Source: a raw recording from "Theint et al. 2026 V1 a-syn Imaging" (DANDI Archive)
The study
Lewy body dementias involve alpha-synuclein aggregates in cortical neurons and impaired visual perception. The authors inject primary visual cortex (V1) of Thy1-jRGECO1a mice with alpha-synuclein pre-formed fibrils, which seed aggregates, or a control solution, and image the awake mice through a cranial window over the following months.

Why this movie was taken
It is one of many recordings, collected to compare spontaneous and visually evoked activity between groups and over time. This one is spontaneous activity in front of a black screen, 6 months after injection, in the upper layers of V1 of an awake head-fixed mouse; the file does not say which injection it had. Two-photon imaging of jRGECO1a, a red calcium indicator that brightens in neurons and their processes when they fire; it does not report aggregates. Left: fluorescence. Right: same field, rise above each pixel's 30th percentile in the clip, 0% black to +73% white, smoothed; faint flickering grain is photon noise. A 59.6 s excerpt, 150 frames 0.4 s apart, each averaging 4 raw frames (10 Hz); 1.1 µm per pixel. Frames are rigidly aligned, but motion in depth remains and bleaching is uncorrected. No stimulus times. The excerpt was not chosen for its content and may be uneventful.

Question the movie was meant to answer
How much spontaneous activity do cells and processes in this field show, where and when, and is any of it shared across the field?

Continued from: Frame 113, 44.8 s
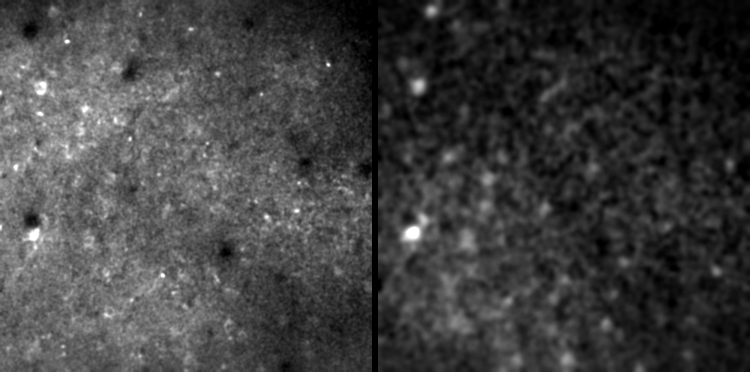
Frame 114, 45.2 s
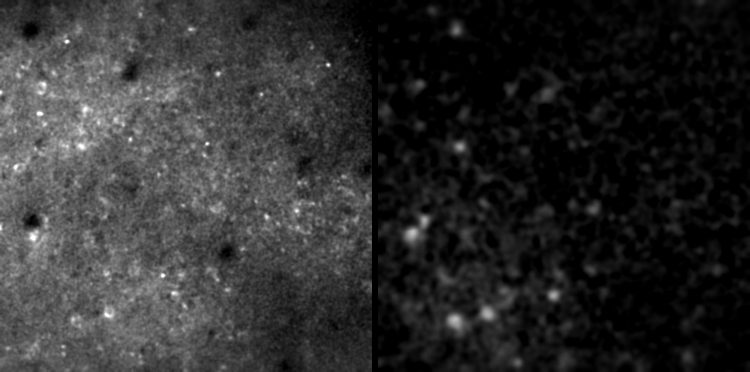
The shared rise collapses within 0.4 s, leaving a different small set of cells active. The neuropil falls to near its floor over most of the field, keeping a weak rise in the lower near region. The soma beside the lower vessel drops from by far the strongest signal to about half, while the small structure at the same vessel's edge persists, and the ring-shaped soma loses most of its signal. The thin oblique segments vanish. Since jRGECO1a in these mice halves in under 0.2 s (PMC6181368), all of these falls are within reach of calcium clearance after a drive that stopped abruptly, and steady landmarks give no sign of a shift in depth.

Against this dark background, three compact lower-field structures emerge, two of them ring-like in the raw fluorescence and probably somata, along with one in the brighter-baseline region. Their late appearance suggests delayed recruitment within the region that was just driven, or independent bursts. Because the diffuse signal around them is falling while they rise, real firing is likely.

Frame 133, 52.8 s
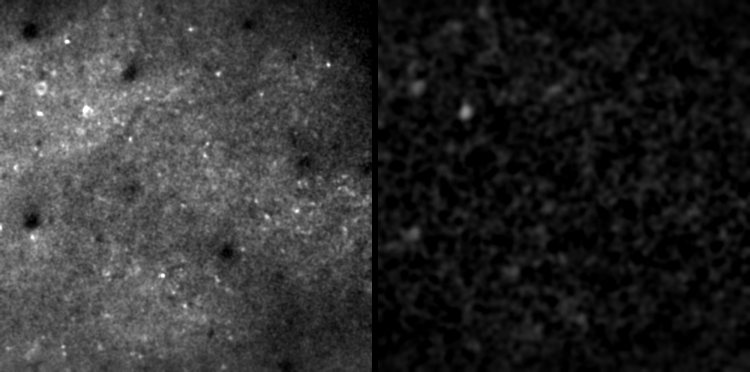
The network has one weak shared phase at 46.0–47.2 s and then mostly isolated cells. After a floor at 45.6 s the neuropil stays about 4–5% above baseline for four frames, and the ring-shaped soma climbs to a peak at 46.4 s, where it is the strongest signal, then declines step by step. By 47.6 s most of that signal is gone but the ring remains clear, so it stayed in plane and the fall reflects less calcium: good evidence of firing. The small structure at the lower vessel's edge is active throughout, and a far-side cell is brightest at 47.2 s.

At 47.6 s a mid-field cell and that far-side cell stand out against silent neuropil, suggesting independent input. Further single cells follow: a soma at the lower border of the brighter-baseline side at 48.4 s, several scattered cells at 49.2 s on another weak neuropil rise, and a lower-field cell at 50.0 s. Activity is near its floor only around 50.4 s. By 51.6 s a weak, field-wide neuropil rise accompanies two spots beside the upper vessel. At 52.8 s those spots have faded, and a compact soma on the brighter-baseline side is active instead: weak shared drive recruits few cells.

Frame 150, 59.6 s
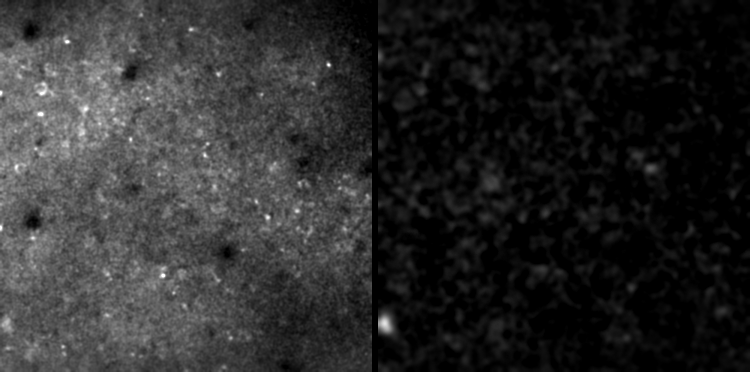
The clip ends with cells firing one after another across several brief, weak shared rises. At 54.0 and 54.4 s the soma beside the lower vessel fires strongly while most neuropil is near its floor. The neuropil then rises across the field to about 7% at 55.2, 56.4 and 58.0 s, falling back between. At 55.2 s an elongated upper mid-field structure, perhaps a dendrite, stands out with a few distant spots, while the vessel-side soma is silent. At 56.4–56.8 s it is the vessel-side soma that fires most strongly, together with the ring-shaped soma and a mid-field cell, and it fades to a weaker signal by 57.2 s. The same cell thus fires both alone and with the population, and successive rises recruit different cells.

At 58.4 s the soma at the lower border of the brighter-baseline side becomes the strongest signal. It drops at 58.8 s and returns at 59.2 and 59.6 s, so it fires repeatedly, against mostly dark neuropil. The ring-shaped soma's outline is clear at 59.6 s with hardly any rise: visibility is not firing. Sparse, staggered activity and brief shared rises alternate to the end.

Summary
This patch of V1 works as a dense mesh of excitatory processes with scattered pyramidal somata, and without visual stimulation it alternated between sparse, staggered firing and brief shared episodes. When a cell fires, calcium entry brightens jRGECO1a; in this mouse line the signal halves within about 0.2 s (PMC6181368), so signals lasting longer mean continued firing. Neuropil rose across most of the field by about 8–15% near 0.0, 4.0, 12.0, 13.2, 20.4, 31.6, 39.6, 41.2–41.6, 43.2 and 44.8 s, with from a few to several dozen cells well above it, and more weakly near 34.0, 35.6–36.8, 46.0–47.2, 55.2, 56.4 and 58.0 s. Near-silence separated some of them, notably at 17.2–17.6 and 38.0–39.2 s. Cells also signalled alone: the soma beside the lower vessel at 18.0–18.4 and 54.0–54.4 s, a lower-field structure at 6.8 and 26.4 s, and a border soma at 58.4–59.6 s. Recurrent, thalamic or arousal-related input could drive the shared rises. A small change in depth lasted from about 10.4 to 16.8 s and another came with the 39.6 s onset; landmarks gave no sign of one at 31.2 or 43.2–45.2 s.

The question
The movie answers this partly. Spontaneous activity is present but usually sparse: typically from none to about a dozen compact structures stand out at once, and two dozen or more at 20.4 and 43.2 s, most often on the brighter-baseline side, where more labelled cells may simply be in plane. Some activity is clearly shared: the neuropil rises together hundreds of micrometres apart, best at 12.0 and 31.6 s, while 4.0 and 35.6 s lean to the far side and 43.2 and 44.8 s to the lower field. Several of the most active somata, including the ring-shaped soma, its neighbour and the vessel-side soma, tend to fire when neuropil is raised (correlations 0.5–0.6, against at most 0.2 for nearly all time-shifted traces); the upper vessel soma, the border soma and the lower-field structure do so weakly or not at all. A general brightness change may add to uniform dips such as 1.2 s, and depth movement limits exact event counts. With unknown injection and unseen behaviour, nothing here bears on alpha-synuclein's effect; two other recordings from the study, also of undisclosed injection, show similar brief field-wide fluctuations.

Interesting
1. The soma beside the lower vessel burst about ten times (for example 9.2 and 10.0, 14.4–15.2, 18.0–18.4, 31.2–32.0, 43.2–44.0, 44.8, 54.0–54.4, 56.4–56.8 s), sometimes alone but more often on raised neuropil. It may be unusually excitable and have both private and shared input. I am confident it fires; fast volumetric imaging with a calcium-insensitive reference fluorophore would settle each event's size.

2. Neuropil and somata sometimes separated: diffuse rises at 34.0 and 36.0 s recruited few cells, while the soma beside the upper vessel peaked as the 31.6 s rise ended. Long-range axons or apical tufts may carry drive that reaches few local cells at once. My confidence is low to moderate; imaging axons and somata in different indicators, motion-corrected, would test it.

3. At 20.4 s dozens of somata emerged over two or three frames and faded over about a second, each at its own pace. Graded rise and fall favour recruitment by a shared drive, though a small depth shift may have revealed some. At 39.6 s an abrupt rise came together with a depth change, as arousal-linked body movement might cause. I am moderately sure of the first and unsure of the second; recording pupil, running and depth position simultaneously would separate these.

